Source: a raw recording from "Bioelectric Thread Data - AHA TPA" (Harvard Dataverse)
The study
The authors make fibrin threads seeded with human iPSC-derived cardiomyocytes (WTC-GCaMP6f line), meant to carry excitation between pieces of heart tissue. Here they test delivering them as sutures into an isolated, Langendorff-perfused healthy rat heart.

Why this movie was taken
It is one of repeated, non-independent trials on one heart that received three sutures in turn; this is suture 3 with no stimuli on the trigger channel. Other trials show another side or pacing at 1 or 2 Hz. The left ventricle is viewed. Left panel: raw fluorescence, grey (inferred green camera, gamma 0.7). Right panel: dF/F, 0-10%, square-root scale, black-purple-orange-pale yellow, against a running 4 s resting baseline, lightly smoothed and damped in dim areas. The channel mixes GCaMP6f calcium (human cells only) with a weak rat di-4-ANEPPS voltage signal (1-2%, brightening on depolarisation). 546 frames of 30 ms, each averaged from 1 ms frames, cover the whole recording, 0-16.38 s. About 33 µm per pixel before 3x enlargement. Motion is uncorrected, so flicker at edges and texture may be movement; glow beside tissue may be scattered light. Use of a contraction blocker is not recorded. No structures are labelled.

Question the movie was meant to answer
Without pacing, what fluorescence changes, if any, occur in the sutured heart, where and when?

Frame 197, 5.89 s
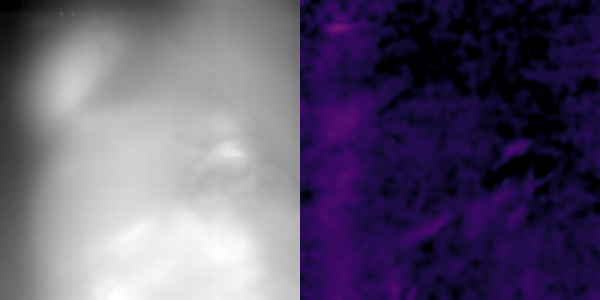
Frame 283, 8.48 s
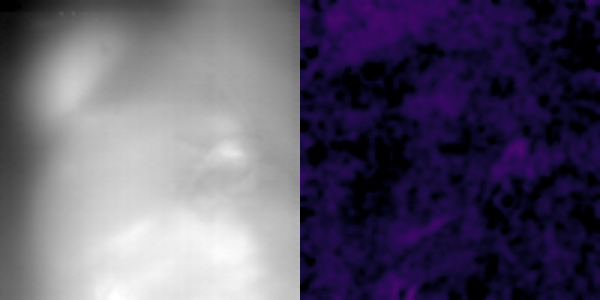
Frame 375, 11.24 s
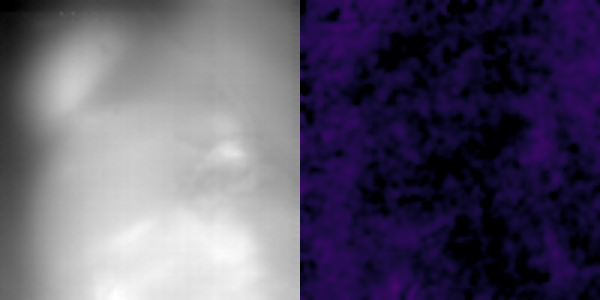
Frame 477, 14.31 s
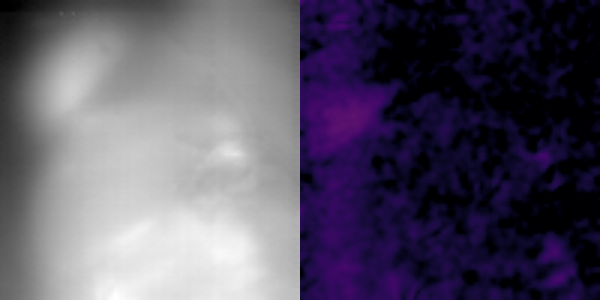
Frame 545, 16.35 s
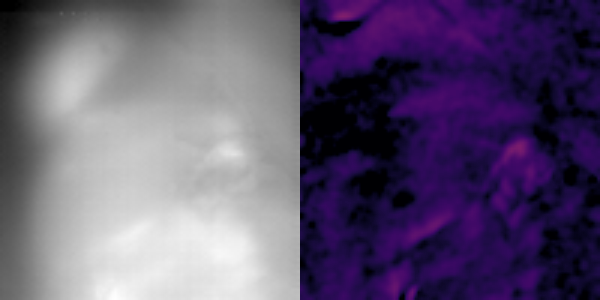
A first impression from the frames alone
Abrupt, held, smooth brightening over the suture that is not tied to a beat. Seen: tissue above the suture is near or below baseline at about 10.6-11.2 s. In the kymograph it then brightens abruptly at about 11.2-11.3 s. At 12.14 s it stands alone as a smooth oval, and it fades from view by about 13 s. It lacks the crescent and dark pits of the 7.45 and 15.87 s shifts, and it starts before the upstroke near 11.3 s. Known: a driven iPSC-cardiomyocyte transient decays within about a second, and the paced trial of this suture gave about 25% lasting 0.4 s. A held step of under 1% is therefore not an ordinary beat. Inference: it could be a sustained calcium rise in a few deep or injured human cells, or in cells that fail to relax. It could equally be a step in depth, focus or blood/perfusate absorption over the thread.

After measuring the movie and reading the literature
Suture area brightens 0.75% once, then stays bright
In one unpaced recording of a rat heart, a half-millimetre area over a stitched-in human-cell thread became about 0.75% brighter in about a third of a second and stayed so to the end; the change is real in the raw images, its cause was not tested, and a shift in fluid or optics over the thread seems likelier than a calcium signal.

The two tests that would settle the cause, a calcium-insensitive channel and a cell-free suture, are not available, so the cause is untested. What follows rests on one event in one film of one heart.

The heart beats regularly, every 0.33-0.36 s, throughout. At about 11.24 s an area of roughly 0.7 by 0.5 mm, over and just above the bright suture patch, brightens by about 0.75% in the raw fluorescence. None of 39 other windows reaches half that size, and four of four interleaved pixel subsets show it. It takes about 0.28 s and begins before the next rat upstroke. The first reader was right about an abrupt, smooth change not tied to a beat.

The reader was wrong that it fades. Against a fixed baseline the offset is 0.80% soon after onset and 0.64% at the end. The disappearance by 13 s is largely the running 4 s baseline. Display, averaging and compression do not produce the step itself, though it is only about one grey level and needs pooled pixels.

Rigid motion is a poor explanation. The lasting displacement is at most 0.06 px, against 0.5 px during the true shift at 7.2 s, and removing local gradients leaves nearly all the step. A brief 0.07 px x-shift does accompany the rise, then reverses while the brightness stays.

In the 1 Hz film of this suture, human-cell calcium rises by over 60% and falls to a tenth in about half a second. A 0.75% rise held for five seconds is not such a beat. The rat upstroke in the area is unchanged, and a slow 8 s position sawtooth shows that something other than the heartbeat moves this preparation. I favour a change in fluid, surface or thread depth, about 60%, by inference; no fluid or object is seen.

Several results count against that. The event is compact, lies on the suture, is mainly a gain, and shares its footprint with the suture's decline in the first five seconds. A lasting calcium rise in a few injured human cells stays at about 20%. An apparent downward sweep did not survive a bootstrap.

Repetition could not be tested: pacing transients or motion swamp the detector in all four other films. The dataset record does not mention the event and no source paper was found. The nearest paper opened, PMC10952556, describes illumination and dye effects on the baseline; a single held step over a cell-seeded suture is what remains undescribed.

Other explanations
1. Sustained calcium rise in a few human cells, deep, injured or failing to relax: about 20-25%. For: compact; on the suture; a faint bright spot near its centre; footprint resembles the suture's early decline; no lasting displacement. Against: hardly decays in 5 s, where driven human cells relax in about 0.5 s at 1 Hz; no fast transient beyond 0.4% appears in the patch. Untested: no calcium-insensitive channel.
2. Rigid in-plane motion of textured tissue: under 5%. Out-of-plane movement or focus is not excluded and is counted with the best explanation.
3. Display, averaging or compression: under 3% for the step. It is in the raw panel, in four of four interleaved pixel subsets; frame differences show only the heart-beat period of 11.4 frames and its harmonics, with no odd/even effect. The step is about one grey level on 8 bits, so it is seen only by pooling pixels. The fade is a display artefact.
4. Rat action potential or ectopic beat: under 2%; held for 5 s, intervals regular.
5. Lamp or camera step: under 3%; the rest of the field does not step.
The remainder is unknown.

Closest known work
Nearest: PMC10952556 (opened, passages), optical mapping of contracting hearts. It says uneven illumination and dye distribution distort the baseline and that two-band ratios remove effects common to both. Same: non-electrical intensity change. Differs, and what is left as new: a single held step over a cell-seeded suture, not tied to contraction, cause unknown.
PMC7264405 (opened, passages): tracking leaves residual illumination-related intensity change, removed by ratiometry. Differs: beat-related, rabbit.
PMC7523067 (opened, passages): GCaMP3 human cardiomyocyte grafts in guinea-pig hearts; drift removed in processing. Differs: beat-like transients; no held step in the passages read.
PMC6004416 (opened, passages): cardiomyocyte fibrin microthreads, Fluo-4 conduction. Differs: in vitro, no delivery to heart.
PMC9662801 (opened, passages): laser-injured cardiac microtissue loses calcium signal; no held rise in the passages read.

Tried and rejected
- Downward sweep at about 8 mm/s (in my first draft): withdrawn. Bootstrap delay interval includes zero, so the speed argument against calcium is dropped too.
- Both flanks dimming as the oval brightens: dropped. Drift-corrected, the left flank (-0.093) is barely outside its null range (-0.088) and the right flank clearly but slightly (-0.15, null to -0.05).
- Additive against multiplicative test: slope 0.006 (0 additive, 0.009 multiplicative), but null slopes -0.005 and -0.008, so uninformative.
- Matching the step to the paced calcium footprint: not attempted; electrode and view differ.
- Exponential against kinked decline at 0-5 s: not separable.
- Field-wide step scans are dominated by motion at dim edges at 7.2 s and after 14 s.
- Repeat in other films: detector swamped.

